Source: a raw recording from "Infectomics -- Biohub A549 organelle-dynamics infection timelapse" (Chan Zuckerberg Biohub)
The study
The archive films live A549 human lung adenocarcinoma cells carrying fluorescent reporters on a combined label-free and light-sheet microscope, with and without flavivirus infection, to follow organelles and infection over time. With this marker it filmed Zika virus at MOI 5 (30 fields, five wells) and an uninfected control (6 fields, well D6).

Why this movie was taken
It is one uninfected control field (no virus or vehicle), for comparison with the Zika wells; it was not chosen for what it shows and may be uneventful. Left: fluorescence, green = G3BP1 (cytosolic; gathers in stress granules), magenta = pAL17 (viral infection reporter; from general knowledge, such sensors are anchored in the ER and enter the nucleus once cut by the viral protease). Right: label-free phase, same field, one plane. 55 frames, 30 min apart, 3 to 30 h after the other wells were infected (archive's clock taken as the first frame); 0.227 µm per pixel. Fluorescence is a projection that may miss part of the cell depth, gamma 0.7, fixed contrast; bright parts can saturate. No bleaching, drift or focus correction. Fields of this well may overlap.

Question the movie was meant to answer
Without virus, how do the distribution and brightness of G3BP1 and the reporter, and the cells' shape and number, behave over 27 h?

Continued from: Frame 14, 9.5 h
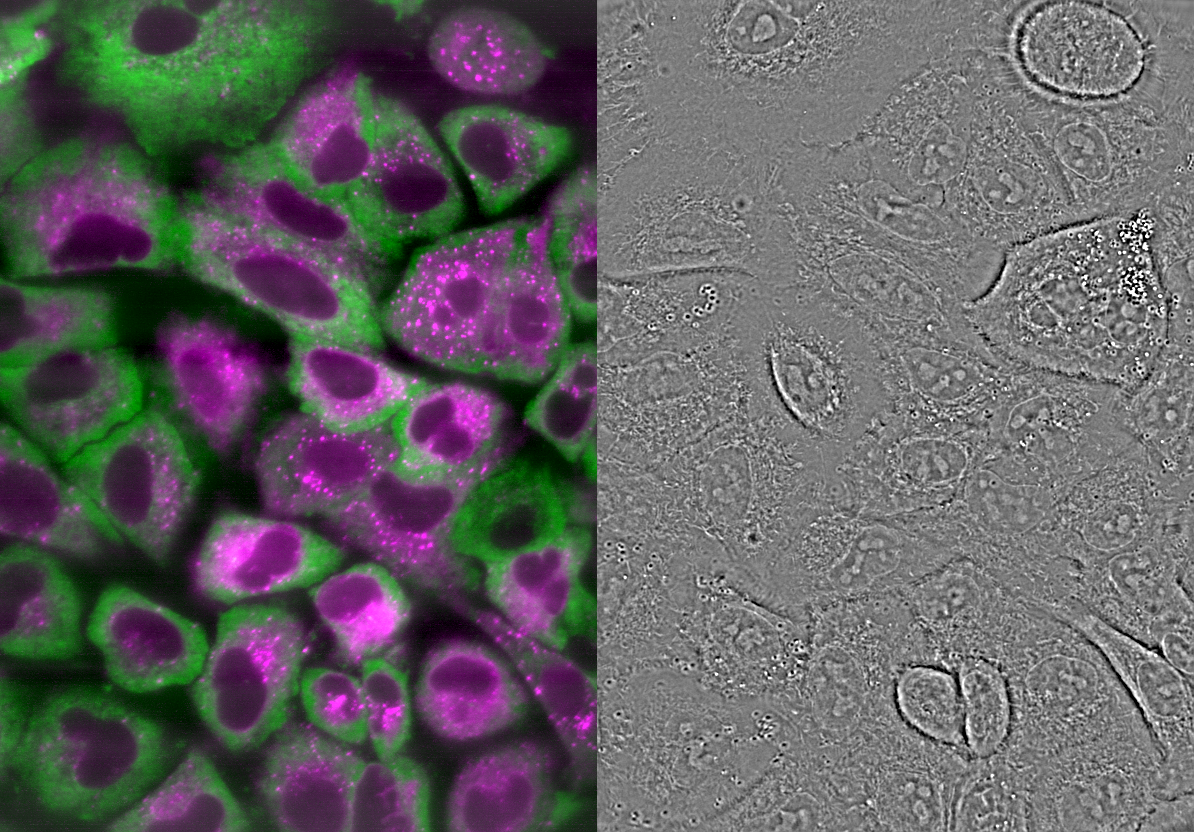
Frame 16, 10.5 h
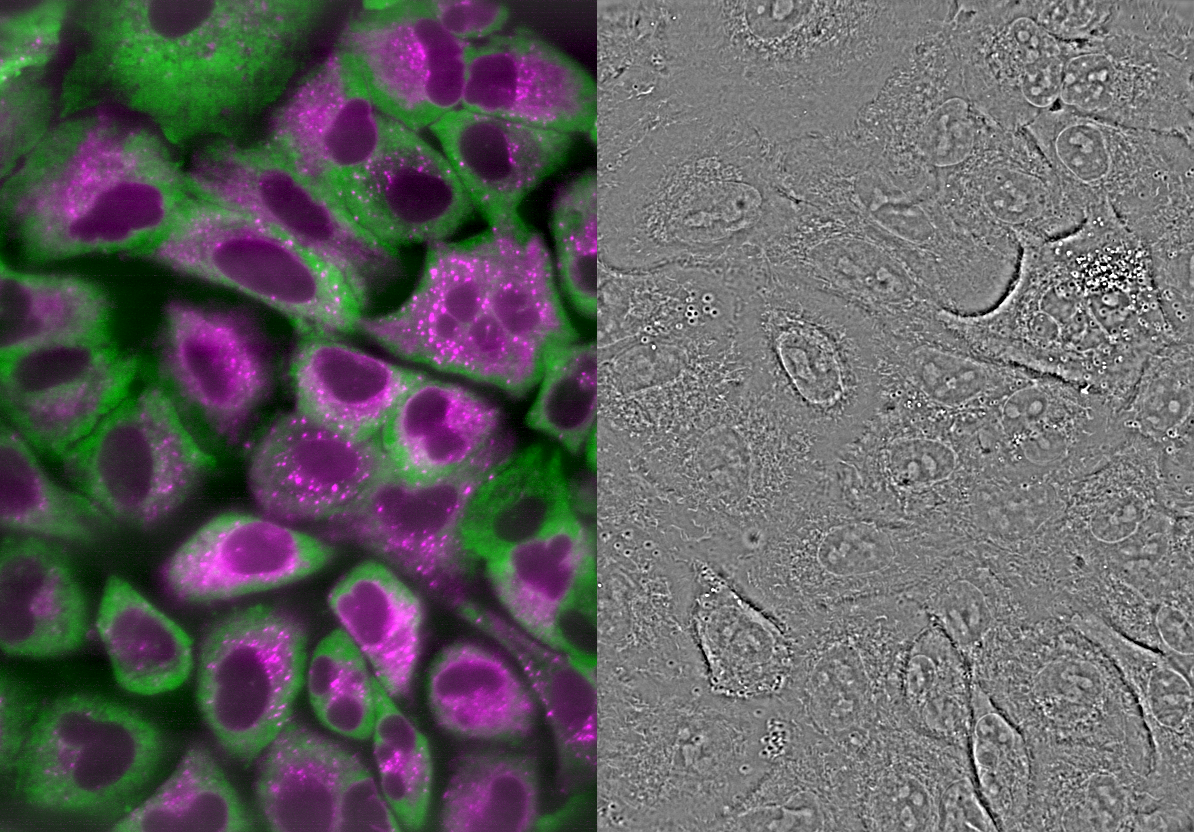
The large binucleate cell at the upper right has completed a two-way division. By 10.0 h it has become two daughters, which flatten by 10.5 h with nucleoli in phase. Its two genomes probably congressed on one bipolar spindle, perhaps by clustering extra centrosomes, so each daughter may inherit about double the usual DNA. The left daughter's nucleus is pinched into unequal lobes, possibly with a separate small nucleus, so segregation may have been imperfect.

The cell from the failed three-way division stays whole and from 10.0 h shows four reporter-poor zones: two large ones, a small one beside the left-hand zone and a new one between them. If these are nuclei rather than vacuoles, the chromosome sets it failed to divide remain together in one cytoplasm, packed unequally. Its edge pulls into a deep concave arc, as contractile tension between adhesions would do.

The bottom daughters separate and elongate; reporter clusters indent or divide their nuclear zones. Left of centre, the blurred nucleus becomes darker again, which favours overlying membrane or focus over cleavage. G3BP1 remains diffuse.

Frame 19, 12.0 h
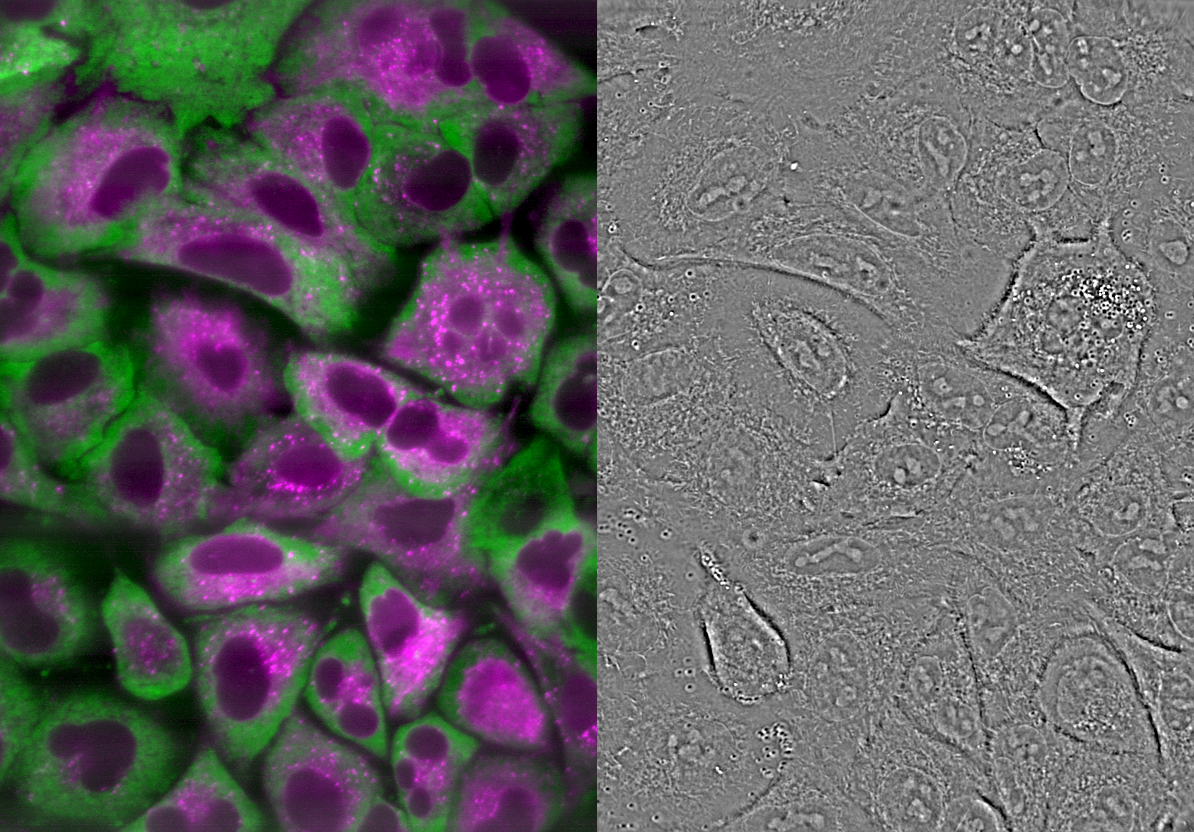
No new division is visible in this interval; the sheet is mostly rearranging. The cell from the failed three-way division contracts between its remaining attachments: its deep concave margin straightens, its body becomes more compact, and short tethers remain at the corners. Its four reporter-poor zones persist, with rims in phase, which favours nuclei over transient vacuoles, so it probably holds all its chromosome sets. Nearby, the cell with puncta around its nucleus draws in one margin and opens a gap, consistent with adhesion release and migration.

The bottom daughters still show separated nuclear zones around reporter clusters, more than two hours after division. Their nuclei may be deeply lobed, ring-shaped around Golgi-like membrane, or fragmented.

In the cell just right of these daughters, the dark nuclear zone progressively disappears beneath reporter by 11.5 h and stays hidden at 12.0 h, while phase still shows a large oval contour. Membranes overlying the nucleus probably explain this, although nuclear entry or leakage cannot be excluded. G3BP1 remains peripheral there and diffuse in the other cells, without clear granules.

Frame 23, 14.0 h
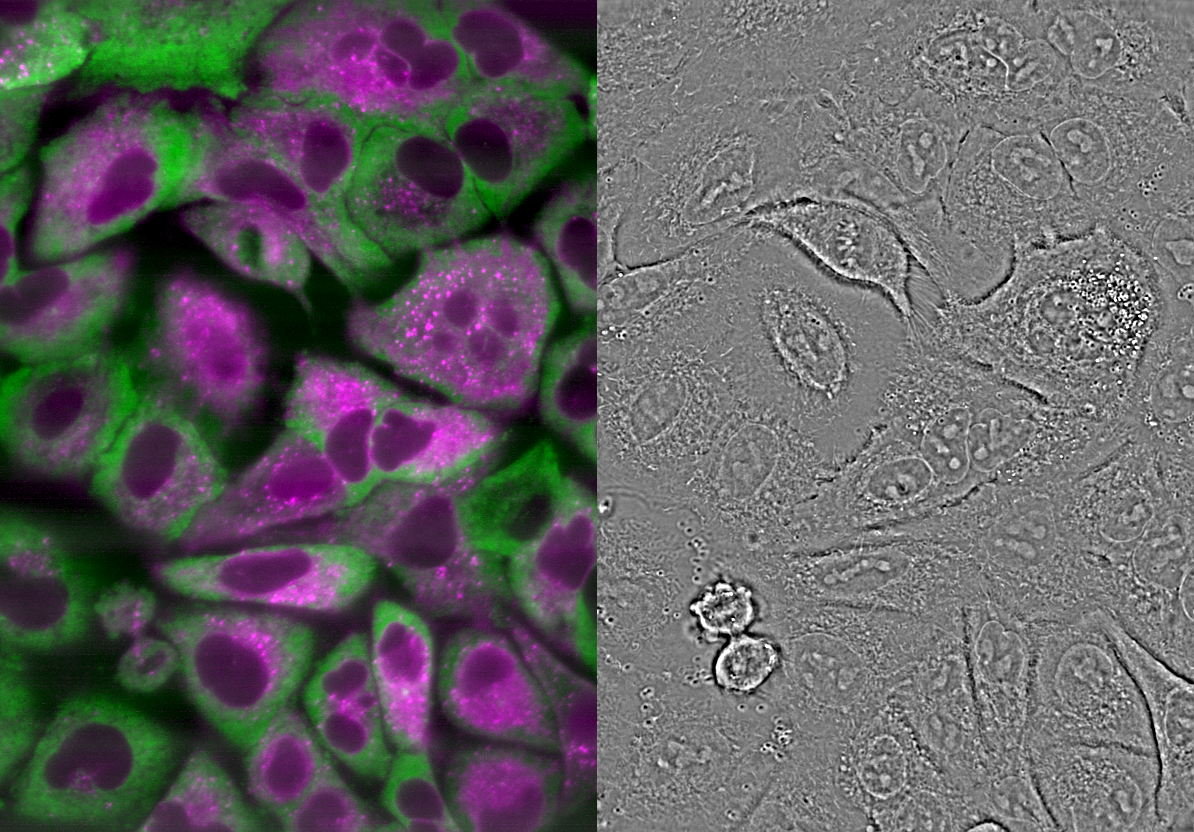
Cell division resumes in three mononucleate cells. Near the bottom, one rounds up at 13.0 h, cleaves by 13.5 h and forms two nucleated daughters by 14.0 h. The teardrop cell at the lower left re-spreads, rounds up at 13.5 h and becomes two small daughters joined by a narrow neck. The upper one blebs strongly, probably from cytokinetic cortical contraction, although death of that daughter is not excluded. Above centre, a broad cell abruptly withdraws to a spindle shape with retraction fibres. Its nucleus gives way to a slot that excludes the reporter, probably condensed chromosomes in metaphase or early anaphase.

The reporter-covered nucleus at the lower right becomes dark again, favouring overlying membrane over cleavage, while the cell left of centre blurs again. The multinucleate cell re-spreads and keeps its four nucleus-like zones. One bottom daughter shows a single main nuclear zone, weakening fragmentation there, but its sister keeps two or three rounded zones around its reporter cluster. G3BP1 remains diffuse.

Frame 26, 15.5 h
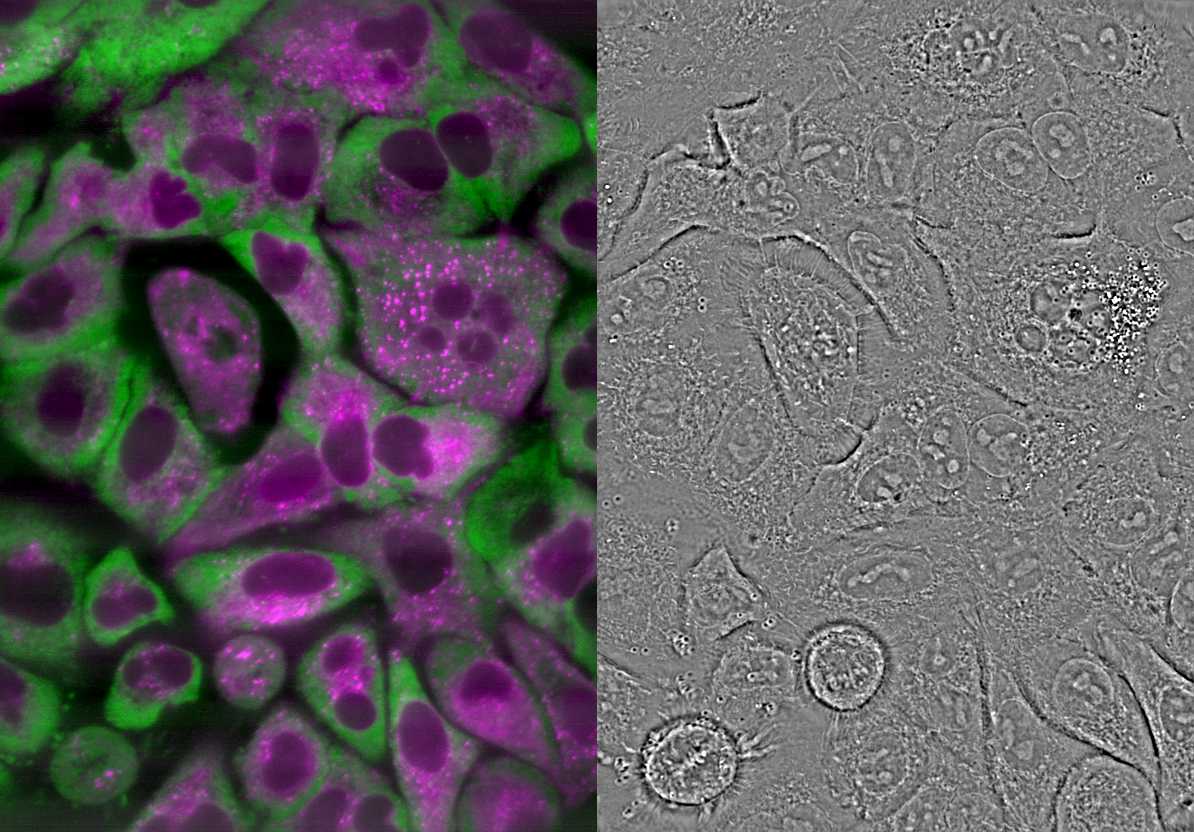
Division now spreads through the field, and entry into mitosis is abrupt. The withdrawn cell above centre was in mitosis: it gives two nucleated daughters by 14.5 h, which flatten, the left one with a lobed nucleus. Its large upper-left neighbour retracts and loses its nucleus at 15.0 h, and has apparently split by 15.5 h.

Three more cells keep nuclei until 15.0 h, then lose them within half an hour. The two at the bottom left round up, one on radiating retraction fibres with a probable metaphase plate in phase. The cell left of centre, whose nucleus kept blurring, retracts around an irregular zone free of reporter, probably condensed chromosomes, so it is cycling normally, with no sign of cleavage.

Both teardrop daughters re-spread with nuclei, excluding death of the blebbing one. The multinucleate cell keeps four nucleus-like zones with rims in phase, strengthening their identity as nuclei, and by 15.5 h a tiny round body that lacks both markers appears between them, perhaps a new vacuole. G3BP1 forms no clear granules.

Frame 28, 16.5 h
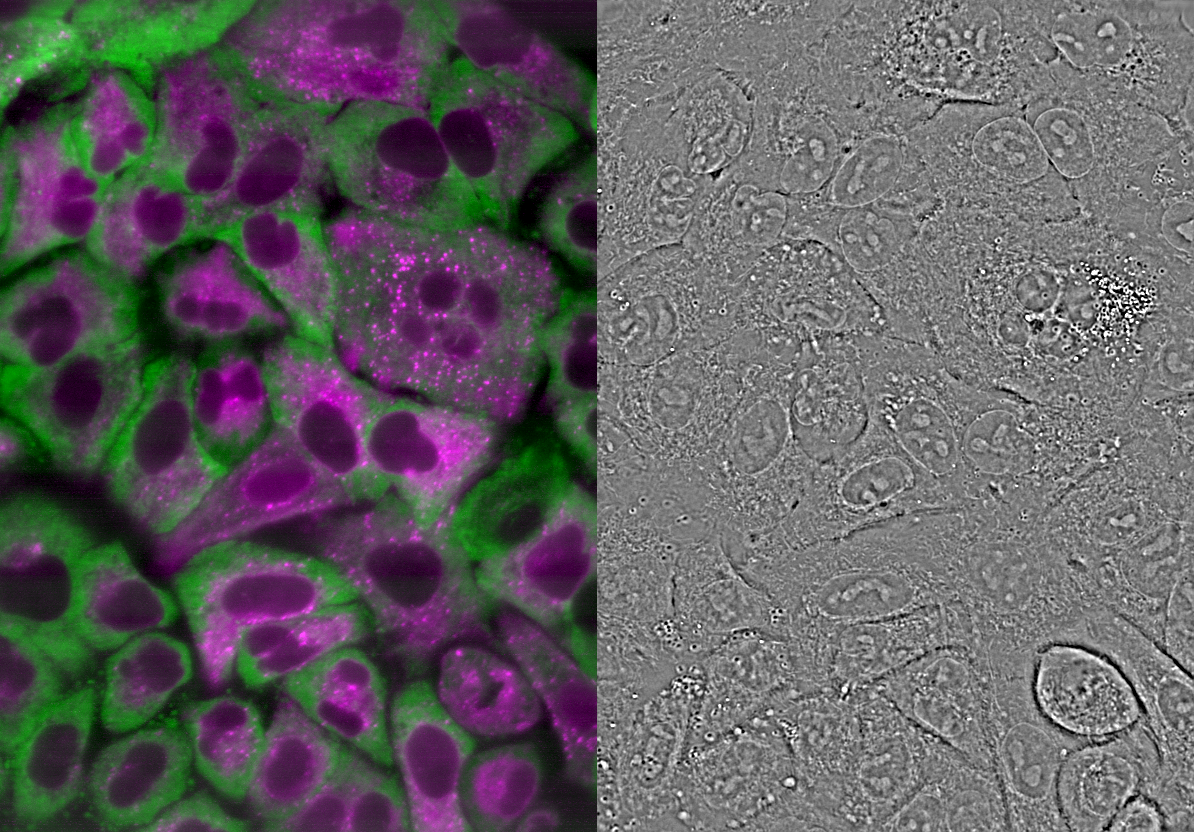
The burst of mitoses is ending in paired daughters, most of them two-way cleavages completed within half an hour. Both rounded cells at the bottom left have split by 16.0 h, and all four daughters are spreading with clear nuclei by 16.5 h, a boundary still lying between each pair. The cell left of centre has also divided. Its daughters exclude reporter from their new nuclei, strengthening the case that its earlier blurring was not cleavage: freed reporter would be expected to be re-imported.

Those nuclei are misshapen. The upper is a row of lobes lying across the division axis, probably membranes closing around a plate-shaped chromosome mass. The lower wraps around bright reporter, suggesting indentation by regathering Golgi-like membranes, though uneven segregation is possible. The upper-left pair, confirmed as two cells, also has lobed nuclei.

Two lower-right neighbours follow: the one at the bottom edge rounds up and has apparently divided by 16.5 h, while the other has just lost its nucleus for a chromosome-like slot. The four-nucleus cell persists, the round body between its nuclei now about 2 µm across, and G3BP1 stays diffuse.

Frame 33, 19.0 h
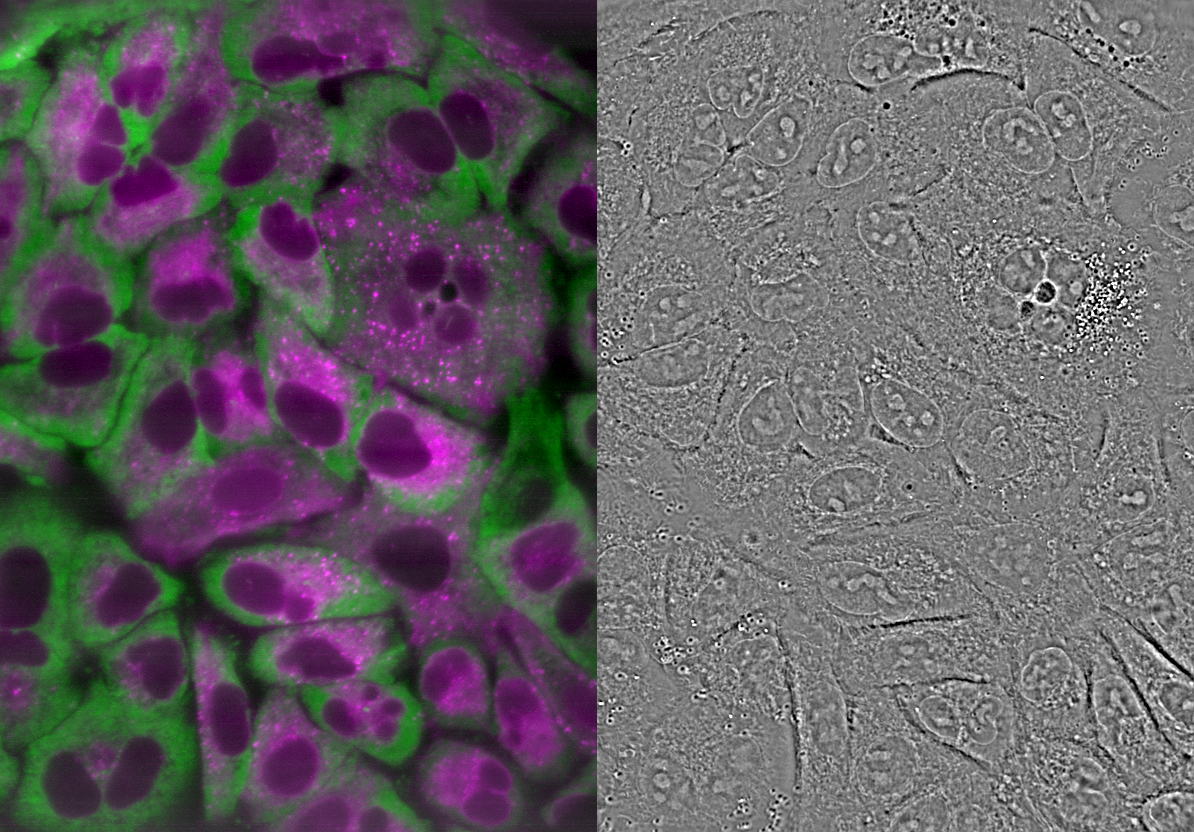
Two bottom-left cells, apparently newborn sisters, have become one binucleate cell. A boundary still lay between them at 16.5 h, but it was disappearing by 17.0 h, and from 17.5 h a single G3BP1-filled cytoplasm holds both nuclei on either side of a reporter cluster. Late furrow regression through an unsevered bridge is likelier than fusion of finished cells.

The lower-right mitotic cell cleaves normally by 17.0 h. Its daughters flatten, with reporter still hazy over their nuclei, as in other thick newborn cells.

Between the four nuclei of the giant cell, the round bodies lacking both markers multiply and grow to about 3 µm, with strong phase contrast, and are probably vacuoles or lipid droplets. The nuclei keep weak reporter signal, which helps distinguish them. Below centre, an interphase nucleus gains a lobe beside clustered reporter, supporting organelle indentation without division. G3BP1 brightens broadly where the upper-left cells crowd together, probably from thickness; no clear granules form.

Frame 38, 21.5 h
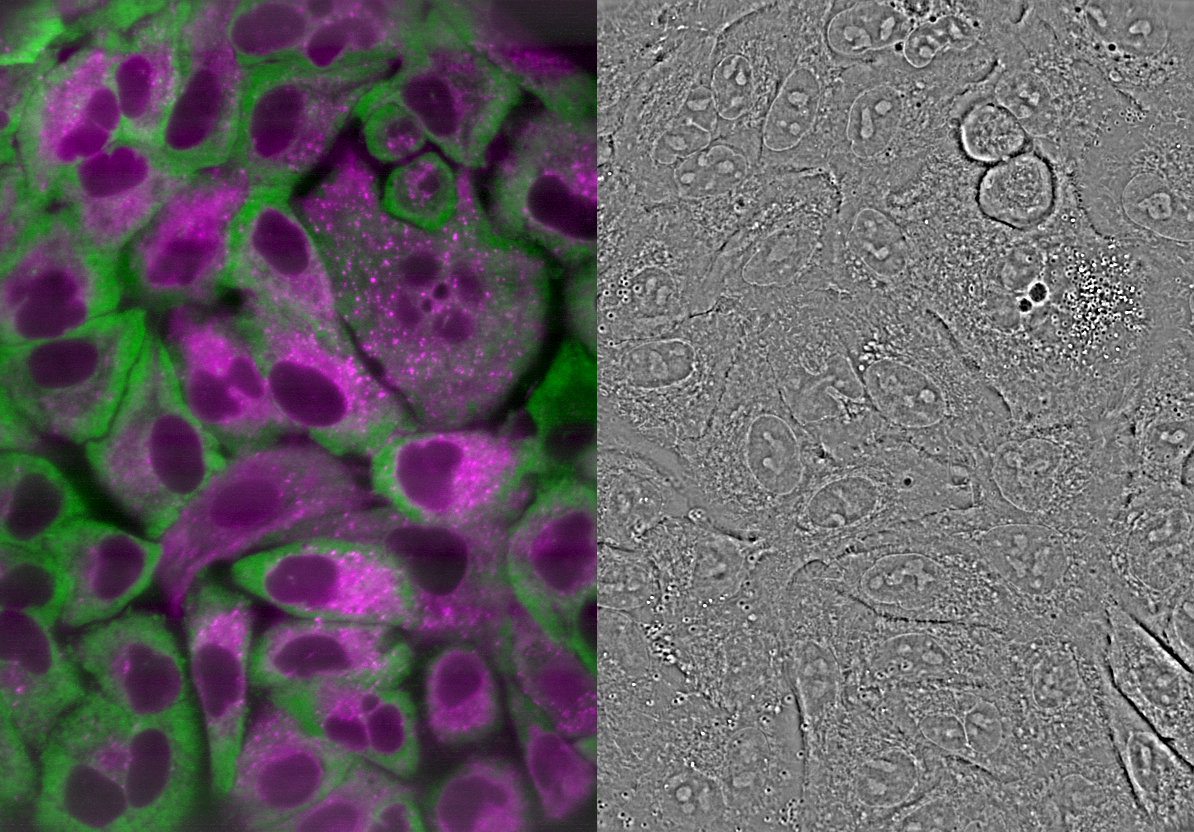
Two more mononucleate cells divide while the rest of the sheet stays in interphase. The left-edge cell rounds up by 19.5 h, is two blebbing daughters at 20.0 h, and has flattened by 20.5 h. At the upper right, one of two neighbours with abutting nuclei still has its nucleus at 20.5 h, is a smooth mitotic ball at 21.0 h, and by 21.5 h has cleaved into two, still round beside the giant cell. Its partner's nucleus stays intact, so they probably do not share a cytoplasm, which usually synchronises mitosis.

The giant cell keeps its four nuclei while the round bodies between them swell and shrink, behaviour more like vacuoles than stable lipid droplets. The bottom-left cell stays binucleate, supporting a failed cytokinesis.

Below centre, the elongated cell loses its nuclear side lobe, favouring reversible deformation or overlying membrane over fragmentation. The broad G3BP1 brightening among the upper-left cells also fades as their nuclei shift, consistent with changing thickness. No clear granules form, and no reporter moves into nuclei.

